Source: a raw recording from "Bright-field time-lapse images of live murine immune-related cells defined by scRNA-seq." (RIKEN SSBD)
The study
The depositors filmed single live mouse cells in bright field, then isolated them with an automated cell picker and profiled them by single-cell RNA sequencing, which gave each cell its type. One set covers three cell lines (T cell, leukemia, hematopoietic progenitor); the other covers primary peripheral blood mononuclear cells (CD4+ T, CD8+ T and B cells).

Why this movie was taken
It is one of many recordings pairing a cell's appearance over time with its sequenced type, and was not chosen for any event. It shows one cell typed as a primary CD4+ T cell. No treatment, stimulus or control is recorded; medium, temperature, substrate and mouse strain are not given. Imaging is greyscale transmitted light, one focal plane, Nikon Ti2-E, 20x objective. There is no fluorescent marker; brightness is optical contrast and depends on focus. There are 30 frames, 1 min apart, 0 to 29 min. The field is 32 x 32 µm, enlarged 4x (bicubic) from 100 x 100 px to 0.08 µm per pixel, with fixed linear contrast and no frames dropped or averaged. The crop appears to be re-centred on the cell in each frame (inferred), so travel cannot be read from its position. Any other cell in view is of unknown type.

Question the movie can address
What do the cell's outline, size and internal contrast look like over 29 min, and do they change?

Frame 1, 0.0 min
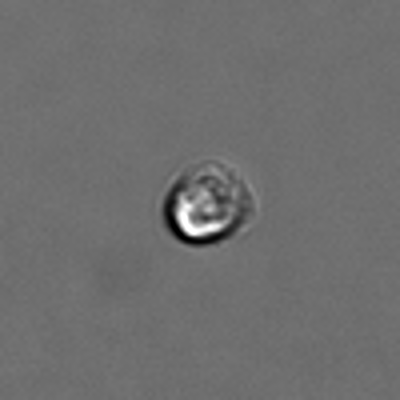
A CD4+ T cell from mouse blood spends most of its life as a small, metabolically quiet cell: a nucleus fills most of its volume, wrapped by a thin layer of cytoplasm with a few mitochondria and vesicles. Beneath the membrane lies an actin-myosin cortex. In other work, cortical tension keeps a non-migrating lymphocyte round, while local actin assembly pushes out ruffles or a leading edge, often opposite a trailing uropod. T-cell receptor stimulation would drive spreading and, over many hours, growth, but no stimulus is recorded here. The movie therefore asks how much this cell's outline, size and interior change on their own over 29 minutes.

At the start the cell is compact, roughly 7 to 8 µm across, the size expected of a resting rather than a blasting lymphocyte. It is intact and refractile, with no bleb or long protrusion, but it is not quite symmetrical. One side has a smooth, steeply curved, high-contrast edge; the opposite side has a fainter, slightly angular margin, possibly a thin cytoplasmic fold or ruffle, although tilt or uneven illumination could contribute. The mottled interior probably combines nuclear texture and overlying organelles, which bright field cannot separate. Whether the asymmetry is active polarity needs later frames.

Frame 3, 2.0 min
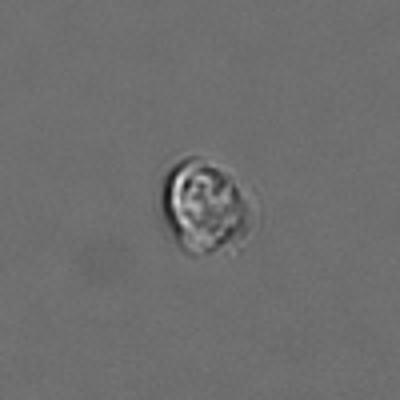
The T cell is reshaping its cortex and pushing out thin membrane, so it is not a passive sphere. Within the first minute the body narrows to an oval about 6 by 7 µm, and a faint, curved sheet stands 1 to 2 µm clear of one flank. By 2 min the sheet lies further along that flank with an irregular edge, while a pale, blunt lobe bulges from the adjacent end and the body lengthens to nearly 8 µm. This supports the ruffle suggested earlier and makes tilt or uneven lighting alone an unlikely explanation.

Actin polymerisation probably drives the sheet, as in lymphocyte lamellipodia elsewhere. The lobe could be an actin-driven protrusion or a pressure-driven bleb where the cortex is weaker. The rim has lost much of its refractility, which would fit flattening, but a focus shift or rolling could also contribute. Minute-scale change points to redistributed cytoplasm and membrane rather than growth, and whether the cell is migrating remains open.

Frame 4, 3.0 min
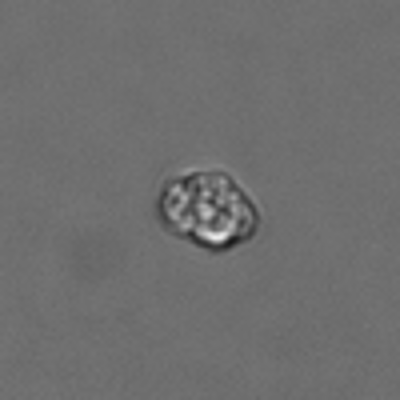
The T cell has changed from a smooth oval to a three-part, lobed body, so its cortex is still reorganising within a minute. A broad lobe now sits at one end, set off from the main body by an indentation, and a smaller one sits at the other. The cell spans about 8 by 6.5 µm, close to its earlier projected size, which again fits redistributed contents rather than growth.

The smooth, high-contrast edge has swung by about 100° but the long axis by only about 60°, and the separate thin sheet is no longer visible. A weakly attached cell turning in place could explain part of the swing, but a rigid turn would move edge and axis together and does not readily explain the added lobe and indentation, so real reshaping must contribute. The broad lobe contains granular, ring-like texture, so it is probably organelle-bearing cytoplasm rather than a clear, freshly inflated bleb. Local myosin contraction may be squeezing cytoplasm around the stiffer nucleus. With lobes at both ends, no single front is evident yet.

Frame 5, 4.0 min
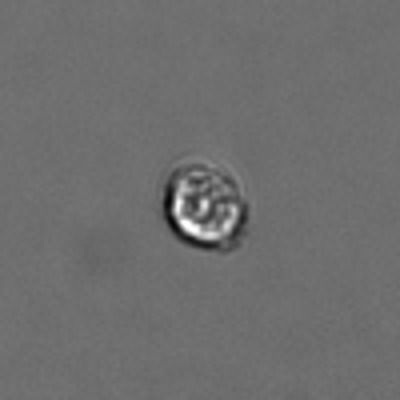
The T cell has pulled back into a compact, nearly round body within a minute, so its lobes were reversible deformations rather than commitment to a stable front and rear. Both end lobes and the indentation are gone as separate features, and the body now measures about 6.5 to 7 µm across, against 8 by 6.5 µm before. A smooth, strongly refractile rim follows much of the margin, as expected if the cell has become rounder and thicker. Cortical myosin tension probably drew the lobes in and returned their cytoplasm to the body. Rolling until the long axis points along the light path is less likely: a quarter roll over the dish would carry the cell about 5 µm, yet it moved only about 1 µm against the static background, so it would have to tip up on one spot. A focus shift may add to the rim contrast.

Rounding is incomplete: one flank keeps a small step, and a faint tag about 1 µm wide projects beside it. The tag may be a remnant of a withdrawn lobe or a new ruffle or bleb; its fate should help tell these apart. Curved structures now stand out inside, but cannot be assigned to nucleus or organelles.

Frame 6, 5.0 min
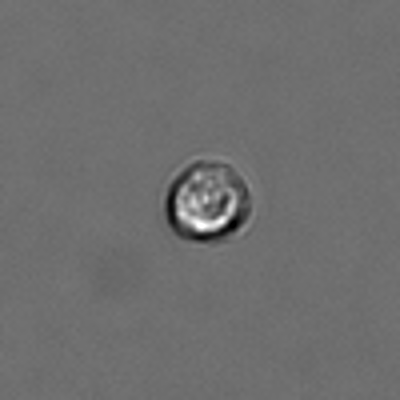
The T cell has held its rounded shape for another minute while smoothing its surface, so cortical tension probably still dominates over protrusion. The body stays about 6.5 to 7 µm across, but the step on its flank has smoothed out and the small tag is gone. The tag lasted too briefly to become a stable uropod or leading edge; a withdrawn lobe remnant, a ruffle or a small bleb could each vanish this fast, so its loss does not settle which it was. The rounded cell also shifted about 2.3 µm against the static background, its largest one-minute step so far, so its attachment is probably weak.

The cell is not uniform around its edge. On the flank that carried the step, a low-contrast crescent about 1 µm wide now lies outside the refractile inner arc. It is probably a thin cap of cytoplasm or a membrane fold beside the thicker, nucleus-filled body, and the tag may have merged into it. Finer mottling has replaced the curved internal structures; the shift is enough for a roll of roughly 40°, but organelle movement or a slight focus change could do the same.

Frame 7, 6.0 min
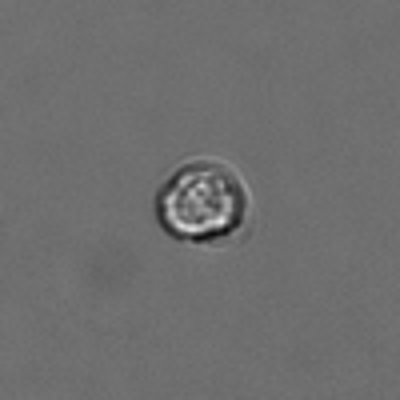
The T cell is loosening from its rounded state and again has thin membrane at its edge, so the smooth shape of the last two minutes was a pause rather than a settled resting form. The body widens slightly to about 7.3 by 6.5 µm and becomes more angular, with a blunt shoulder on one side and a shallow inward bend along the lower-contrast sheet's flank. There, a very faint curved edge stands up to about 1 µm clear of the body. Its local separation makes it more likely a thin lamella or fold than the optical fringe that follows the whole outline.

The cytoplasmic cap has given way to a more continuous refractile rim. It may have been drawn into the body while actin extended new membrane beside it. A roll that merely turned the same fold into a different view is less likely, because the cell moved less than 0.5 µm over the dish, though tilting in place remains possible. The modest size change fits redistribution, and one faint sheet does not establish a migrating front.

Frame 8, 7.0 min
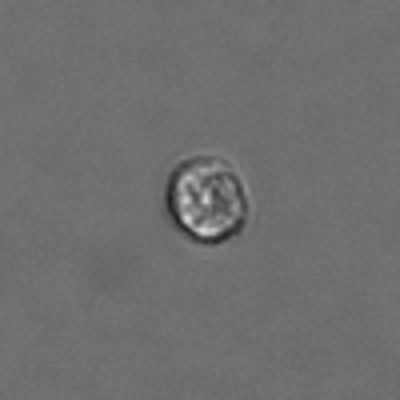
The T cell has taken back the faint sheet and smoothed its outline within a minute, so this protrusion was again exploratory and did not become a leading edge. The shoulder and inward bend have largely rounded out into an oval of about 7 by 6.5 µm, with only a slight corner left near the sheet's former site. Projected size has barely changed, which fits membrane and cytoplasm being folded back under cortical tension. The cell again moved less than 0.5 µm, so rolling is unlikely to have hidden the sheet, although tilting in place could.

At one end, a dark internal arc now separates a paler cap, 1 to 1.5 µm wide, from the denser body. It resembles the crescent at 5 min and is probably nucleus-free cytoplasm beside an off-centre nucleus, though a fold over the cell would look similar. The continuous bright inner band has broken into patches, and coarse internal structure is clearer. Slight flattening or tilting could expose this texture, but a focus shift could do the same.

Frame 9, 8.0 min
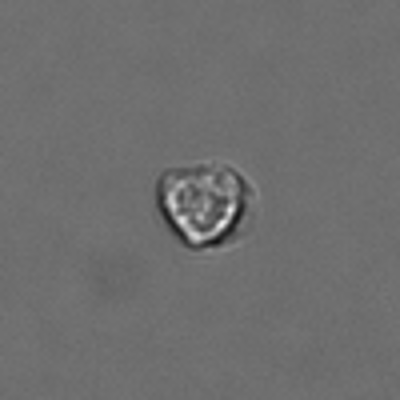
The T cell has broken out of its oval within a minute, drawing one end to a blunt point while the opposite end broadens into two shoulders with a shallow dip between them. The body is now about 7 by 6.7 µm, close to its earlier size, so membrane and cytoplasm have probably been redistributed again. Uneven cortical tension could produce this wedge, with contraction narrowing one end and displaced cytoplasm filling the shoulders.

Thin membrane has returned along one flank: a faint edge stands about 1 µm clear beside one shoulder, and another faint edge lies near the pointed end. They may belong to one actin-driven sheet, but no continuous margin joins them. The pale cap is no longer distinct, although paler material occupies the shoulders, as if nucleus-poor cytoplasm had been split between them; rolling could give a similar view. The wedge resembles early polarity, yet the sheet lies mainly to the side rather than at the broad end, so front and rear remain unassigned.

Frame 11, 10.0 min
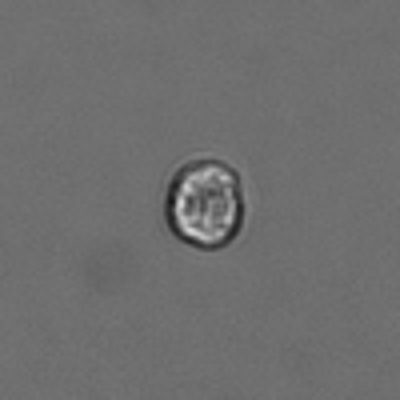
The T cell has abandoned its wedge and pulled in its thin membrane, so the hint of polarity at 8 min did not last. By 9 min the point and shoulders have merged into a nearly round body about 6.5 to 7 µm across, and the sheet's flank carries only a dark, irregular tag about 1 µm long. By 10 min the tag is gone and the cell is a smooth oval of about 7.4 by 6.2 µm, with one small notch on that side.

Rounding with a brief tag also occurred at 4 to 5 min. Here the tag follows a sheet on the same flank, which favours a crumpled remnant of withdrawn membrane, though a new ruffle or bleb remains possible. Cortical myosin tension is probably overcoming local actin-driven protrusion again. The now almost continuous, heavy rim fits a rounder, thicker cell, but a focus shift could strengthen it. Internal streaks have also changed, perhaps through rolling or organelle movement.

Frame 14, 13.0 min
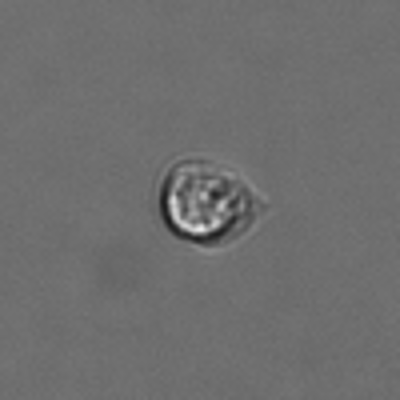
The T cell has protruded twice in three minutes with a near-round pause between, so cortical tension and protrusion are still alternating. By 11 min one end is drawn into a short beak about 1 µm long, with a shallow indentation beside it. The beak is bounded by the body's dark rim, so it is probably a cytoplasm-filled pinch rather than a thin sheet. It is gone by 12 min, when the body is an oval of about 7 by 6 µm with faint material just outside one flank.

By 13 min that flank tapers into a very thin, pointed sheet reaching 1 to 2 µm past the denser body, which stays about 7 µm across. Actin assembly probably extended it, perhaps from the faint material. The opposite side keeps a smooth, heavy rim, but the rim has been heavier on about that side in nearly every minute since the start, so it may owe something to lighting as well as to thickness; the sheet is the firmer sign of polarity. Its point lies roughly a quarter turn from the beak and on the flank that carried the sheets at 1 to 2 and 8 min, so this flank may protrude repeatedly. A thin leading edge or a trailing membrane strand could both look like this, so front and rear remain unassigned.

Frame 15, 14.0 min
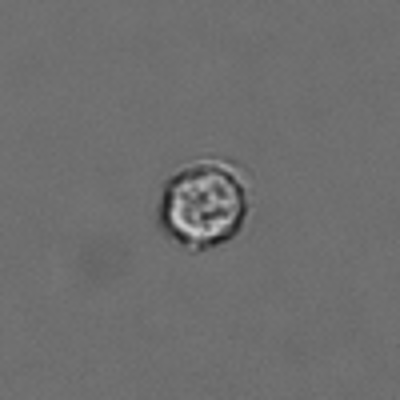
The T cell has withdrawn the pointed sheet and rounded up within a minute, so even this marked asymmetry did not become a lasting front or rear. The body is now almost circular, about 6.5 to 7 µm across, and the heavy rim that bordered only one side at 13 min runs nearly all the way round. Cortical myosin tension probably pulled the thin membrane and its cytoplasm back, leaving a more uniformly thick edge, although rolling could have turned the sheet out of view and focus affects rim contrast.

One small site breaks the rim: a pale spot with a dark neighbour projects about 0.5 µm, roughly a quarter turn from the sheet's former tip and close to where the beak stood at 11 min. As in earlier roundings, it may be crumpled membrane, a small bleb or a new ruffle; its position makes a direct remnant of the sheet's tip less certain and suggests that the cortex or membrane at the beak's site yields more easily. A faint crescent hugs another flank, too close to the body to separate a membrane fold from an optical fringe.

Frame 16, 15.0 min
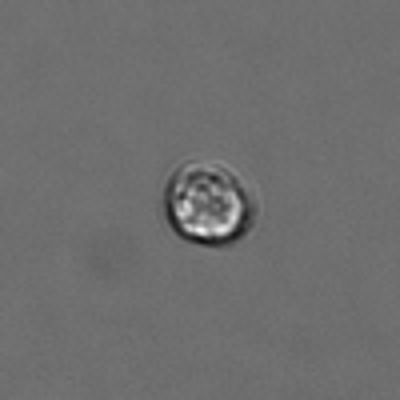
The T cell stays rounded for another minute but becomes thick on one side and thin on the other, so its cytoplasm keeps rearranging without a large protrusion. The body remains about 6.5 to 7 µm across, and the small rim-breaking projection has gone, too brief to be a stable uropod or front.

On the flank that carried the faint crescent, the heavy rim has weakened and a paler cap about 1 µm wide now lies between a thin outer edge and a dark internal arc. This makes a real fold or cytoplasmic layer there more likely than a fringe alone. As at 5 and 7 min, it is probably nucleus-poor cytoplasm beside an off-centre nucleus. The opposite side has a heavier rim and brighter inner band, so the cell may have tilted or rolled; a focus shift could add to this. A faint smudge outside an adjacent flank may be new thin membrane, but it is too indistinct to call a ruffle.

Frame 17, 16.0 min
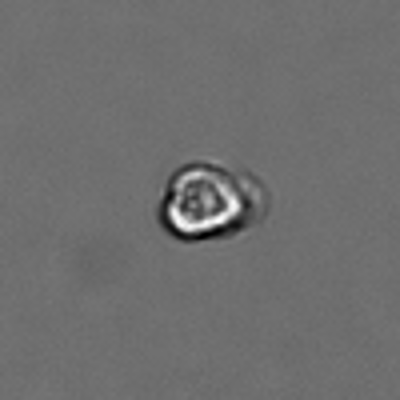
The T cell has pushed a thin, rounded sheet out of its flank within a minute, ending the rounded pause. A faint curved margin now stands about 1.5 µm clear of the body, on the flank where the indistinct smudge lay at 15 min, so that smudge was probably early protrusion. Actin assembly could spread such a sheet, although its smooth arc and pale contents would also fit a shallow bleb.

The denser body has become a blunt wedge of about 7.2 by 6.1 µm, with a corner pointing into the sheet and a small notch in the rim on the opposite side. Cytoplasm may be shifting toward the protrusion while the cortex contracts elsewhere. This alignment of body and sheet is more like early polarity than the side-placed sheet at 8 min, but migration is not shown. The pale cap has given way to a broad refractile band, through rolling, local thickening or a focus shift.

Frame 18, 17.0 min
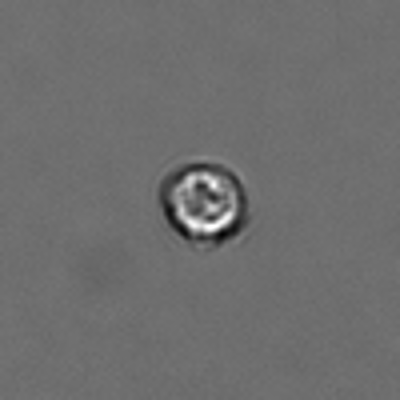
The T cell has taken back its sheet and rounded up within a minute, so the alignment of body and protrusion at 16 min did not mature into a lasting front. The wedge's corner and the notch opposite it have smoothed into a nearly circular body of about 6.8 by 6.3 µm. Cortical myosin tension probably pulled the thin membrane in, although rolling could have turned the sheet over or under the body. A shallow bleb could also retract this quickly: in Arp3-depleted killer T cells, blebs expand in about 19 s and retract in about 32 s (PMC7028084). Its loss therefore does not reveal what drove it.

A tiny pale bump with a dark neighbour, projecting about 0.5 µm, now interrupts the rim roughly a quarter turn from the sheet's former site. It stands at almost the same place on the outline as the bump at 14 min and the beak at 11 min. Repeated deformation at one site suggests a locally weaker or membrane-rich patch of cortex more than surplus membrane carried round from the sheet, although a new bleb or ruffle there is equally possible. Coarse dark patches have appeared inside, through organelle movement, rolling or a focus change.

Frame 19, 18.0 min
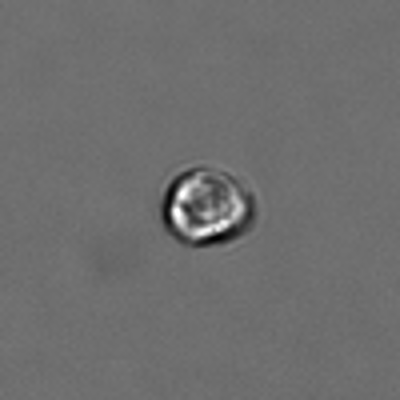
The T cell has left its rounded state again within a minute, pulling one flank straight and pushing a blunt shoulder out beside it. The body has gone from near-circular to a skewed shape of about 7.3 by 6.4 µm. The tiny bump at the rim is gone, and a nearly straight, heavily refractile edge now runs close to its former site, so the surplus membrane was probably taken up, or the bump turned out of view.

The shoulder carries a dark lip up to about 1 µm wide that ends in an abrupt step, near where a faint smudge lay outside the rim at 17 min. Cortical contraction along the straight flank could be pushing cytoplasm into it, with or without local actin assembly; unlike earlier sheets, it stays joined to the body. The rim beyond the step has thinned, and a rounded, mottled area has replaced the coarse dark patches. That area may be the nucleus, but rolling or a focus shift could also expose it.

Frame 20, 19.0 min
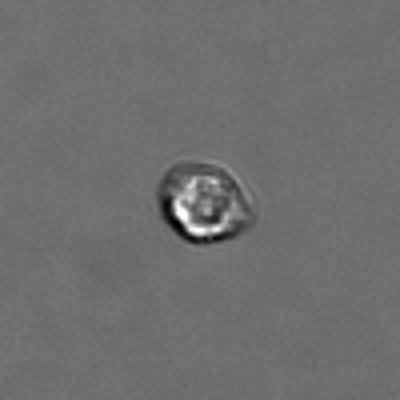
The T cell has spread thin cytoplasm around roughly half of its edge within a minute, leaving its dense body off-centre. The outline has widened to about 8 by 6.7 µm. A low-contrast margin 1 to 2 µm wide now lies outside a broken refractile ring, where a heavy rim ran at 18 min. The margin is continuous with the body, so it is probably flattened, nucleus-poor cytoplasm, with the nucleus likely within the ring. Actin assembly could have spread it, although rolling could also have turned a thin side into view and a focus shift may weaken its rim.

The blunt shoulder has become a pale, tapered corner, and a nearly straight edge now runs where its step was. That edge suggests membrane under tension between the corner and the new margin. The flank that was straight at 18 min has rounded out but keeps its heavy rim, giving a broad thick-to-thin asymmetry. Thin material both around the side and at the corner still leaves no clear front.

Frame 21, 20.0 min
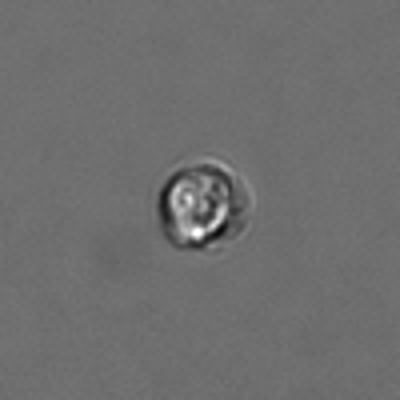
The T cell has gathered its dense contents into a compact body within a minute while spreading a very thin sheet from one flank. The broad margin around the upper side has largely given way to a dark rim. Beside the former tapered corner, a faint curved edge now stands 1.5 to 2 µm clear of a body about 7 by 6 µm. Cortical contraction may have drawn cytoplasm inward while actin assembly fanned the corner into a lamella; alternatively, rolling brought the earlier margin round to this side.

The sheet's contents barely differ from the medium and a short dark streak crosses it from the body, which fits a thin, folded or ruffled lamella better than a smooth bleb. Thin membrane is now mostly on one flank, but one frame does not establish a front. A compact, very bright spot has appeared near the lower rim, possibly a vesicle or a lens effect at a membrane fold; rolling or a focus shift could explain it and the altered interior.

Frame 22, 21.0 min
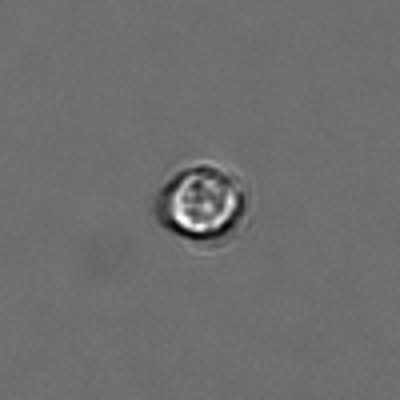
The T cell has drawn in much of its thin sheet and rounded its dense body within a minute, so membrane gathered on one flank again did not become a lasting front. The sheet's curved edge, 1.5 to 2 µm clear of the body at 20 min, has shrunk to faint, broken lines that run about 1 µm outside that flank and on round the adjacent end. They stand slightly farther out than the optical fringe elsewhere, so a low, very thin skirt of membrane probably remains. Cortical myosin tension probably pulled the rest back, although tilting could have tucked it under the body.

On the flank opposite the former sheet, a low-contrast, wedge-shaped cap about 1 µm wide now interrupts the heavy rim, giving an outline of about 7 by 6 µm. It is probably nucleus-poor cytoplasm squeezed aside as the body rounded, perhaps from the paler corner seen at 20 min; it could also be the start of a new protrusion. The compact bright spot has given way to a beaded inner band, which weakens the vesicle reading and favours a lens effect near the rim.

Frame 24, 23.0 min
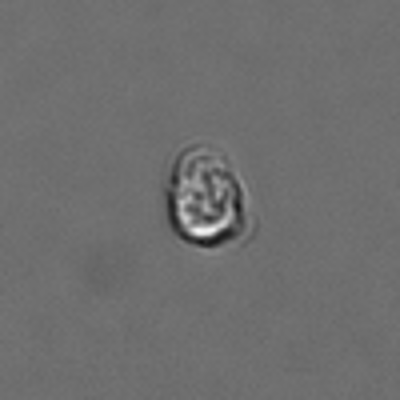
The T cell has moved its thin cytoplasm to another side and then stretched into its longest single-lobed shape since early in the movie, so its pauses in rounded form remain brief. By 22 min the wedge-shaped cap is gone and a heavy rim runs along that flank, while a low-contrast margin about 1 µm wide covers roughly the opposite side. New protrusion there is the simpler reading: rolling half-way round would carry the cell about 10 µm, yet it moved less than 1 µm, so only turning in place could swap the two sides.

By 23 min a broad, pale lobe extends about 2 µm from the end near that margin, making the cell about 8 by 6 µm, against 6.5 by 6 µm before. A notch on one flank and a step on the other mark the lobe's base, so cortical contraction there may be pushing cytoplasm forward, with or without actin assembly. Streaks inside the lobe argue against a clear, fresh bleb. The far end keeps its thick rim, which resembles front-rear polarity, but a faint edge of thin membrane stands about 1 µm clear beside that far end, and earlier reversals keep the axis provisional.

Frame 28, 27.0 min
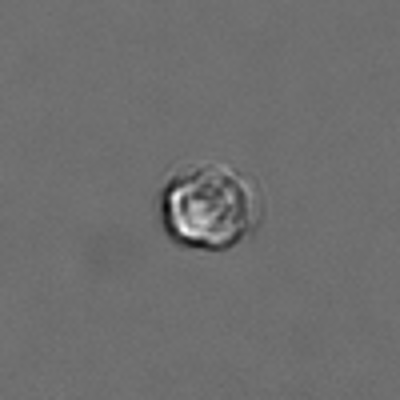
The T cell has withdrawn its broad lobe and gone through another cycle of protrusion and rounding, so the axis at 23 min was transient. By 24 min the lobe is only a blunt apex on a body about 7 µm across, and its basal notch and step have smoothed out. By 25 min a short point rises on one flank while a faint sheet stands about 1 µm clear on roughly the opposite side, near the faint edge seen at 23 min. Protrusion at two separated sites argues against one dominant front.

By 26 min point and sheet are gone and the body is about 6.6 by 6.1 µm, with a heavy rim along both flanks. Cortical myosin tension has probably thickened it, though rolling or a focus shift could contribute. By 27 min it widens again to nearly 7 µm and becomes angular, with two shallow indentations. A thinner edge and a faint curved line about 1 µm outside it suggest renewed thin membrane. Projected size stays in its earlier range, giving no sign of growth.

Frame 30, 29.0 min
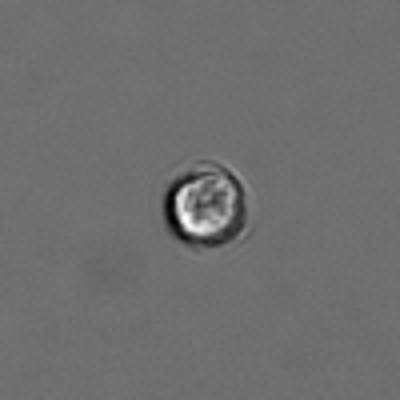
The T cell ends the movie as it has behaved throughout, extending membrane and then rounding up. By 28 min the body has narrowed to about 7.2 by 6.2 µm with a nearly straight flank and one tapered end. A very faint sheet reaches 1 to 1.5 µm beyond that flank, near the line seen at 27 min, so that line was probably real thin membrane. A small dark-edged loop inside the opposite end could be a folded lobe or an organelle.

By 29 min the sheet is gone and the body is nearly round with a heavy rim, probably through cortical myosin tension, though tilting or focus could contribute. A pale crescent up to 1 µm wide overlaps one end, its outer edge continuous with the rim, as expected of a membrane fold or cytoplasmic cap.

Over 29 minutes the cell remodels its outline within minutes, yet shows no sustained growth or division. It makes no lasting front, although its detached thin sheets all rise from the same half of the cell. Against the static background it jitters by about 1 µm a minute but ends within 1 µm of where it began, so it did not migrate. It is active at its cortex but small, like a resting lymphocyte.

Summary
A small CD4+ T cell sets its shape by balancing cortical tension against local membrane protrusion, with a nucleus probably filling most of its volume. In other lymphocytes, actin assembly extends thin sheets and myosin contraction rounds the cell; neither protein is labelled here. This cell began compact with one thick and one thin side (0 min), put out a sheet and lobes (1–3 min), then rounded (4–5 min). It repeated such changes throughout. Sheets appeared around 6, 8, 13, 16, 20, 25 and 27–28 min, each mostly withdrawn or turned out of view within a minute or two, and near-round shapes returned around 9, 12, 14–15, 17, 26 and 29 min. Thin cytoplasm covered roughly half the edge at 19 min, and a broad lobe extended at 23 min, but neither became a lasting front. The cell ended nearly round with a pale crescent at one end, within 1 µm of its starting place. It stayed intact and did not divide, migrate or visibly grow. Tilting or turning in place and focus shifts may account for some changes; it moved too little for extensive rolling within most single minutes.

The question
The outline and internal contrast change from minute to minute, while size shows no sustained trend: the outlined area, optical fringe included, varies by about 5% and averages the same in the first and last ten minutes. The cell ranges from a near circle of 6.5–7 µm (14, 29 min) to shapes about 8 µm long (3, 19, 23 min), with angular or thin-edged forms between (6, 13, 20 min). The rim alternates between nearly even and one-sided, and the mottled interior keeps rearranging. The movie answers clearly for outline and only partly for size, because one focal plane gives projected width, not volume. It answers partly for internal contrast: the change is plain, but organelle movement cannot be separated from tilting, turning or focus.

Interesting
1. Rounded shapes recur every few minutes, possibly reflecting pulses of cortical contractility. Reversibility is clear, but a rhythm is uncertain at one frame per minute. Imaging every few seconds with labelled actin and myosin, with and without myosin or Arp2/3 inhibitors, would test it.

2. The cell keeps a side preference through all its reshaping. Its rim is heavier in about the same direction in 29 of 30 frames, and its detached thin sheets (1–2, 6, 8, 13, 16, 20, 23, 25 and 27–28 min) all rise from the half facing roughly away from it. Small beaks or bumps also recur at one site (11, 14 and 17 min). This could be a weak, lasting polarity in a cell held in one orientation. Lighting could produce or exaggerate the rim bias and make sheets easier to see on one side: most of five other cells examined lack a fixed dark-rim bias, but one shares it. Confidence is moderate for the sheets and low for the rim. Rotating the dish, or labelling the nucleus, centrosome and uropod proteins, would separate these.

3. The cell reshapes its edge without going anywhere. Measured against the static background pattern, it shifts about 0.9 µm a minute, never strays more than 2.6 µm from its start and ends 0.8 µm away, while several other cells in the dataset shift by several µm in many single minutes. Human naive CD4+ T cells responding to CCL21 crawl at about 14 µm/min when adherent and swim at about 6 µm/min when not (PMC10562802). The lack of drift suggests that this cell was tethered or loosely attached but lacked a migratory cue or enough adhesion to use. This assumes that the pattern is fixed and the stage stayed in place. Interference reflection imaging of the contact, on plain and ICAM-1-coated surfaces with or without chemokine, would test this.

